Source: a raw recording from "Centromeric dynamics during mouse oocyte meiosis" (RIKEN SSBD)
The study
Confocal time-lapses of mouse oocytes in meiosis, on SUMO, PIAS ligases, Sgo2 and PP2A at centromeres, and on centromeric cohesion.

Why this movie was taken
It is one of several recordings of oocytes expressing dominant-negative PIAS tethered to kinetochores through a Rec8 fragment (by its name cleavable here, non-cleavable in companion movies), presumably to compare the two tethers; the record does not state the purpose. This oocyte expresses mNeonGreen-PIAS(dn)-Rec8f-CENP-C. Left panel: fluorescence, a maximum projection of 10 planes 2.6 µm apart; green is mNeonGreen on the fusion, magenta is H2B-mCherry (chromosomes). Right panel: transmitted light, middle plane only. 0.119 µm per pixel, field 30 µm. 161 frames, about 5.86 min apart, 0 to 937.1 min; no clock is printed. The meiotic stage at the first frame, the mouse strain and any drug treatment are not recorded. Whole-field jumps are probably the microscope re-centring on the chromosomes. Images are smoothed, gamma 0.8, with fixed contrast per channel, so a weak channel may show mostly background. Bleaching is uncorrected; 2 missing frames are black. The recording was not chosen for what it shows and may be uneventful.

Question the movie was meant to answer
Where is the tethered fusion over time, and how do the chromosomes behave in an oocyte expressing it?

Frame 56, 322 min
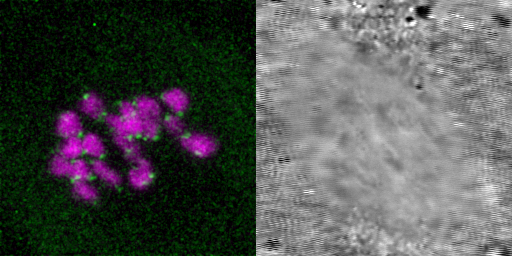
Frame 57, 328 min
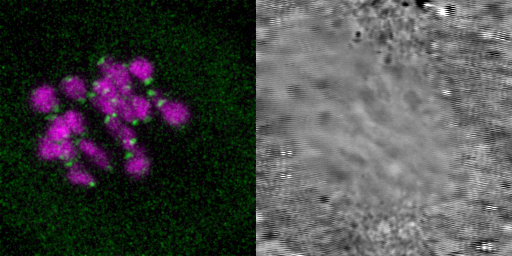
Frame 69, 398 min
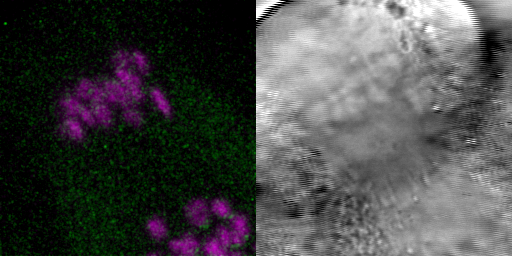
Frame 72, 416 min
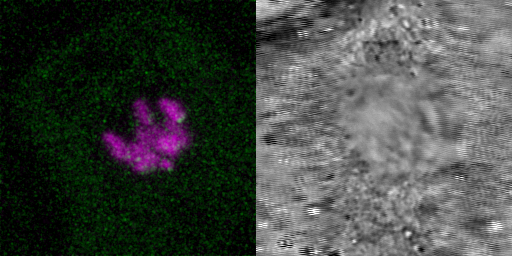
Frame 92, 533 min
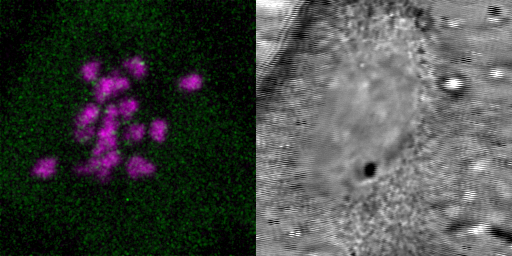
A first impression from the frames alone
Centromeric fusion drops sharply but incompletely as homologues separate. Seen in the frames: distinct foci sit at bivalent tips up to 387-392 min. At 398 min they hardly stand out in either set, and by 404-416 min the brightest keep about a third of their earlier contrast, although H2B in the retained set has nearly recovered. They then hold at about half the metaphase level until 480 min. Established knowledge: separase cleaves Rec8 at anaphase I, while Sgo2-PP2A protects centromeric Rec8. Inference: the drop fits separase cutting only part of the Rec8 linkers, so the tether may report separase access at the kinetochore itself, and the remainder may be a protected or rebound pool. The drop is faster than the slow fading before it, which argues against bleaching alone. Focus splitting, depth and movement remain alternatives.

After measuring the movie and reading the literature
Kinetochore-tethered protein dims as chromosome pairs separate
In three of three mouse egg cells carrying a probably cuttable linker, a glowing protein at the centromeres dimmed as paired chromosomes separated, but one of three cells with the uncuttable version dimmed as much at first, so cutting is possible and not shown.

The tests that would show separase as the cause were not possible here: no separase block, no Sgo2 depletion, no uncut kinetochore marker, no raw stacks. What follows is therefore about an observed dimming, with the mechanism untested.

The fusion is a fluorescent dominant-negative PIAS held at kinetochores by CENP-C through a Rec8 piece that, by name, separase can cut. If so, loss at anaphase I is an expected, probably intended result (inference).

In the main movie foci are clear at 392 min and faint at 398 min, as homologues part. With ranks matched for half the centromeres, contrast falls to 0.48-0.63 of metaphase, below any earlier shifted window (0.73-1.05). H2B dims too at 398 min and the set touches the edge to 410 min, but at 416 min H2B is back and foci are not. Integrated green returns to its expected half within 7-12 frames, so no lasting loss of total signal is shown.

The contrast drop occurs in 3 of 3 cleavable oocytes. It also occurs fully in 1 of 3 non-cleavable ones (L27, 0.51) and slightly in another (L10, 0.82), and the second, dimmer set falls as deeply with either tether. The immediate drop is thus not specific to the cleavable tether. Three to five frames after separation the groups do not overlap (0.52-0.69, 3 oocytes; 0.86-1.10, 3 oocytes). But the window was chosen afterwards, and L27's value there rests on two frames and probably on the other chromosome set. At 6-11 and 15-22 frames the groups overlap again. Late levels are lower in cleavable oocytes (3 v 2), narrowly at 30-45 frames. Integrated green falls briefly in 2 of 3 cleavable oocytes and lastingly in none.

The movie is a maximum projection of planes 2.6 µm apart, smoothed and clipped. Foci between planes, a tilting set and crowding in the compact plate could produce part or all of the first dip. I put some true cleavage-dependent loss at about 45%, and an optical dip alone at about 40%. The first reader's protected pool has no direct evidence; one cleavable oocyte rebounds to 1.15.

The source record gives no result and I did not find the paper. The nearest opened work uses H2B-tethered Rec8 and Scc1 separase sensors in mouse oocytes (PMC12017502); only the kinetochore location, and possibly incomplete loss there, would be new.

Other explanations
1. Optical and projection dip only (depth, coarse z sampling, motion): about 40% as sole cause. For: the other, dimmer set falls to similar raw levels in non-cleavable (27/52, 22/67) and cleavable (27/66, 22/65) movies; L27 falls to 0.51; if the L27 set at frame 78 is the one at the right edge at frame 75, it went from 22 to 63 in three frames (identity inferred). Against: main stays low at frame 72 with H2B recovered, and non-cleavable L10 and L15 are higher at +3..5.
2. Focus splitting or crowding in the compact plate: about 10% as sole cause. For: peak height stays below metaphase while integrated green returns in main. Against: L10 and L15 also compact, with less loss.
3. Bleaching or slow decline: under 5% for the sudden drop. Present in every movie (net contrast 1.3-1.7 times higher 20-30 frames earlier) and probably contributes to the late level.
4. Differences in expression, background or imaging between oocytes: not excluded, and could make the group gap with 3 v 3.

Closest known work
Nearest: PMC12017502 (passages opened). Mouse oocytes with H2B-tethered Scc1 and Rec8(297-506) separase sensors, followed at polar body extrusion. Same: a Rec8-fragment linker read by fluorescence loss in meiosis I. Differs: on H2B, not at kinetochores. Left as new: only the kinetochore location and the possible incomplete loss there.
PMC12436617 (passages opened): chromosome-tethered Scc1 sensor in wild-type and separase-null mouse oocytes; has the control missing here; no kinetochore tether.
PMC8629431 (passages opened): argues that Rec8 at the centromere proper is cleaved in meiosis I while some pericentromeric Rec8 stays protected; uses CENP-C-targeted TEV protease, not this tether.
PMC4412405 (passages opened): in C. elegans GFP::CPAR-1 is lost from chromosomes at anaphase I, separase-dependent, with a mutant that is not lost; different organism and substrate.
PMC5612927 (searched within, no match for 'sensor' or 'CENP-C'): abstract says Sgo2 protects centromeric cohesin in meiosis I.

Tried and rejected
Tests the claim needs and that could not be run: separase inhibition or loss; Sgo2 depletion; a kinetochore marker in the same cell that is not cut; per-centromere volumes in raw stacks; the two unopened oocytes (movie limit used). A check of set identity in L27 and L39 by tracking was not run, since the call budget is used up; this weakens the group comparison.
A first all-frame measurement printed nothing, apparently a time-out, and was replaced. Comparing brightest foci without matching ranks exaggerates the drop. Raw late contrast looked similar in both constructs (0.51-0.64 v 0.49-0.71); only after noise subtraction are cleavable oocytes lower, and the gap is small. Wider-kernel contrast also meets in the first window (0.55-0.63 v 0.63-1.11) and separates at +3..5 (0.59-0.70 v 0.85-1.05). L27 has no chromosomes in view in the sampled frames from 80.

